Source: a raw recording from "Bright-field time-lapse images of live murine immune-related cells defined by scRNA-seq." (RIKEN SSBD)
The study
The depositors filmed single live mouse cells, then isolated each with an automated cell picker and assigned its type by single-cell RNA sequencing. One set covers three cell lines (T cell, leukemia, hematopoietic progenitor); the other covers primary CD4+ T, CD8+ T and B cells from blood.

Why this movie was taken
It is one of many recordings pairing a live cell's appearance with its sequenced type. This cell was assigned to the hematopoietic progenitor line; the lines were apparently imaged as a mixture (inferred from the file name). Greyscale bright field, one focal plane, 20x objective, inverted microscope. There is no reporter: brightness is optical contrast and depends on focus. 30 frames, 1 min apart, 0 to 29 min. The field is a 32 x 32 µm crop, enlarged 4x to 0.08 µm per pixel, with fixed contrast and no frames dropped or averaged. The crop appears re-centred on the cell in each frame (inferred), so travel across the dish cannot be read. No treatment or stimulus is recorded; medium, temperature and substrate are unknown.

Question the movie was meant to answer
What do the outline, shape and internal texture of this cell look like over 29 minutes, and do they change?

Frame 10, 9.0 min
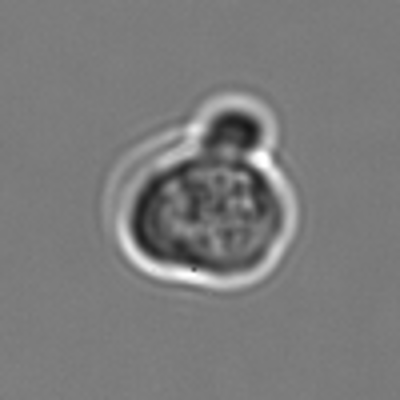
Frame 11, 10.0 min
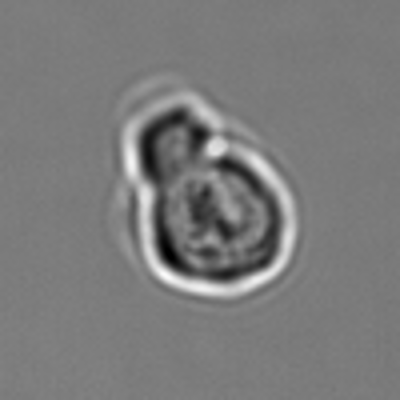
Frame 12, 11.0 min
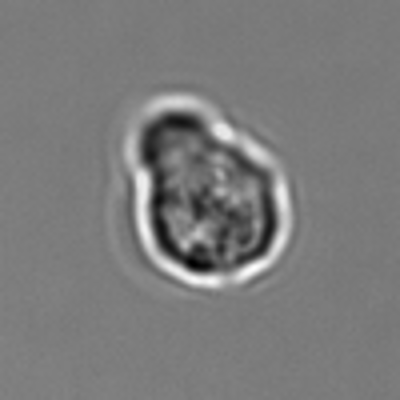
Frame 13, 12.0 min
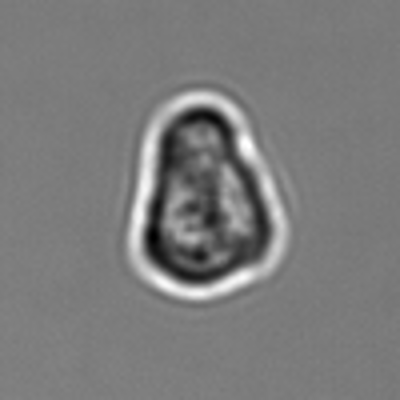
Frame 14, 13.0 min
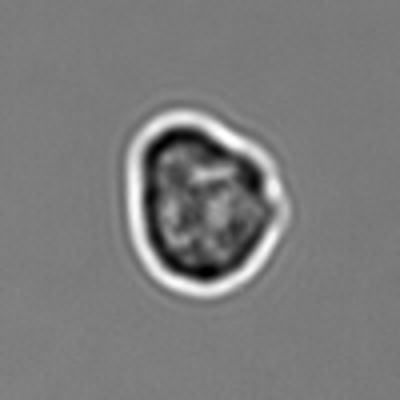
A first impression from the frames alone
A single cortical cleft outlives the knob and swings one way, then back: reversible turning of the cell. Seen: one bright, sharp cleft beside the knob is present in every frame from 8 to 13 min, while the neck opens, the knob becomes a pear end and the pear collapses. It turns counter-clockwise round the cell's centre by roughly 50° from 8 to 10 min, holds, then turns back by roughly 60° by 13 min (estimated by eye). The notes record the knob's swing and partial return, but they do not follow this cleft as one persistent structure. Inference: a furrow lasting at least five minutes on a surface that changes every minute would be local cortical memory, for example a stable actomyosin patch or a membrane fold. Its there-and-back path suggests torsional rocking, as of a cell held at one point, or a contraction patch that migrates and returns. At 13 min cleft and lobe no longer move together, so rigid rotation cannot explain everything.

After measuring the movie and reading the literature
Bright notch beside a cell's knob follows it
In one blood progenitor cell a bright notch beside an outpushed knob shifts round the cell edge with the knob and then partly back, but only that side of the knob's base moves back, so the picture fits a knob opening out and not a cell that turns and turns back.

In one progenitor cell, a bleb-like knob swings round the edge, becomes a pear-shaped end and is gone by 14 min. The first reader followed a bright cleft beside it and proposed a lasting cortical landmark and a cell that turns and turns back.

The strongest counter-evidence to a plain optical reading comes first. At equal curvature, the cleft is brighter than nearly all dents in two other movies in frames 9 and 10 (6% and 0% as bright). It is ordinary in frames 11 and 12, and intermediate in frame 13. So extra material at the neck at 8-9 min is possible, although contrast differs between movies and there were too few matches within this one.

The dent is real in 5 of 5 frames from 8 to 12 min, at 37, 59, 99, 89 and 63 degrees. Thus it goes forward 62 degrees and back 36. At 13 min two dents compete, at 13 and 66 degrees, and the reader's larger return and its parting from the lobe depend on choosing the first.

The dent is one flank of the lobe's neck. From 6 to 12 min its angle follows the lobe tip (r 0.98; steps 0.94), better than in 92-94% of 50 overlapping windows elsewhere. The opposite flank is the decisive comparison: it goes forward to 154 degrees and then stays (151, 150), while the cleft returns 36 degrees and the tip 28. A rigid turn back would carry both flanks. The angle between flanks opens from 34 to 87 degrees. So the return is one flank and the tip moving while the neck opens.

Halo overlap explains at least part of the brightness. Concavity goes with brighter halo in 24 of 24 other frames here and 147 of 150 frames in five movies, though the correlation is modest. A fitted kernel predicts a maximum at 6 of 6 clicked spots, but over-predicts and is partly circular.

Interior texture cannot decide rotation: the control works, real pairs match no better than unrelated frames. Dents link over six or more frames in 39% of 28 sharp starts against 6% by chance, as a lasting lobe or a lasting furrow would both give.

By eye, 2 of 5 other movies show lobes with dents; none clearly shows this swing. The cause, any fold and any tether are untested. Single-plane projection could contribute to the angles.

The record reports no analysis. The nearest paper opened describes bleb-base invaginations in Ba/F3 cells. What is left as new is a one-cell description of a shifting neck, of low interest.

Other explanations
1. Real membrane fold or actomyosin furrow at the neck, adding brightness: about 0.15. For: excess brightness in frames 9-10; linked dents last 6 or more frames in 39% of 28 sharp starts against 6% in shuffled, rotated frames. Against: ordinary brightness in frames 11-12; a lasting lobe also gives long links; bright field cannot tell.
2. Whole cell turns and turns back: about 0.05. For: tip and clockwise flank both return 28-36 deg. Against: the opposite flank returns 4 deg, which a rigid turn forbids. Texture test: control rotation of 30 deg recovered with r 0.99, but pairs from frames 9 to 14 give 0.35-0.58, inside the unrelated-frame null (95th percentile 0.59), so it neither shows nor excludes turning. A tether is untested.
3. New dent each minute: about 0.05. One-minute sampling cannot strictly exclude it. Smooth tracking in frames 9-13 is against it, but the 13-deg dent at 13 min may well be new.
4. Data handling: no frames were averaged or dropped per the record. Recentring cannot change cleft-lobe geometry. Enlargement and one focal plane limit how sharply a dent is resolved; defocus and clipping can alter brightness. A lobe tilting out of focus could change projected angles, so part of the swing could be a projection effect.

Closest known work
PMC13213987 (opened, passages), nearest: membrane invaginations at the bleb base in PMA-stimulated Ba/F3 cells, appearing with bleb expansion and fading with retraction. Same: a bleb-base feature tied to the bleb's life. Different: membrane dye and CLEM; no swing round the cell in the passages read. Left as new: only this unlabelled neck's 62-deg forward shift and one-sided return, in one cell.
PMC3989058 (opened, passages): bleb review with membrane flow and actin at bleb necks. Same: necks as local structures. Different: no swing described there.
PMC8982894 (opened, passages): periodic contraction waves that travel round mouse blastomeres. Same: deformation moving round a rounded cell. Different: periodic; here one episode.
PMC9337749 (opened): bleb review; my words gave no passage on circus movement.
PMC4328143 (opened): stable-bleb cells; my words found no match.
PMC3212573 (not opened; abstract): pseudopods of cells in liquid.
Blebs travelling round the periphery ('circus movements') are a lead from general knowledge; two searches returned no paper testing it.

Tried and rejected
Halo-brightness kymograph: other rim arcs (about 210-260 deg) compete. Brightest-peak tracking jumps between arcs. Interior-texture rotation: no power on real pairs. Persistence null: uninformative in plate11_22, plate3_86 and plate8_45 (nulls 0.42, 0.62, 0.29) and too few starts (2) in plate1_24. Outer-outline concavities: noisy. Curvature-matched brightness inside this movie: 1-3 matches for frames 9-11. My first explanation, that the whole neck went there and back with the lobe and that its brightness was just halo, was narrowed after a check. One search was refused at the limit.

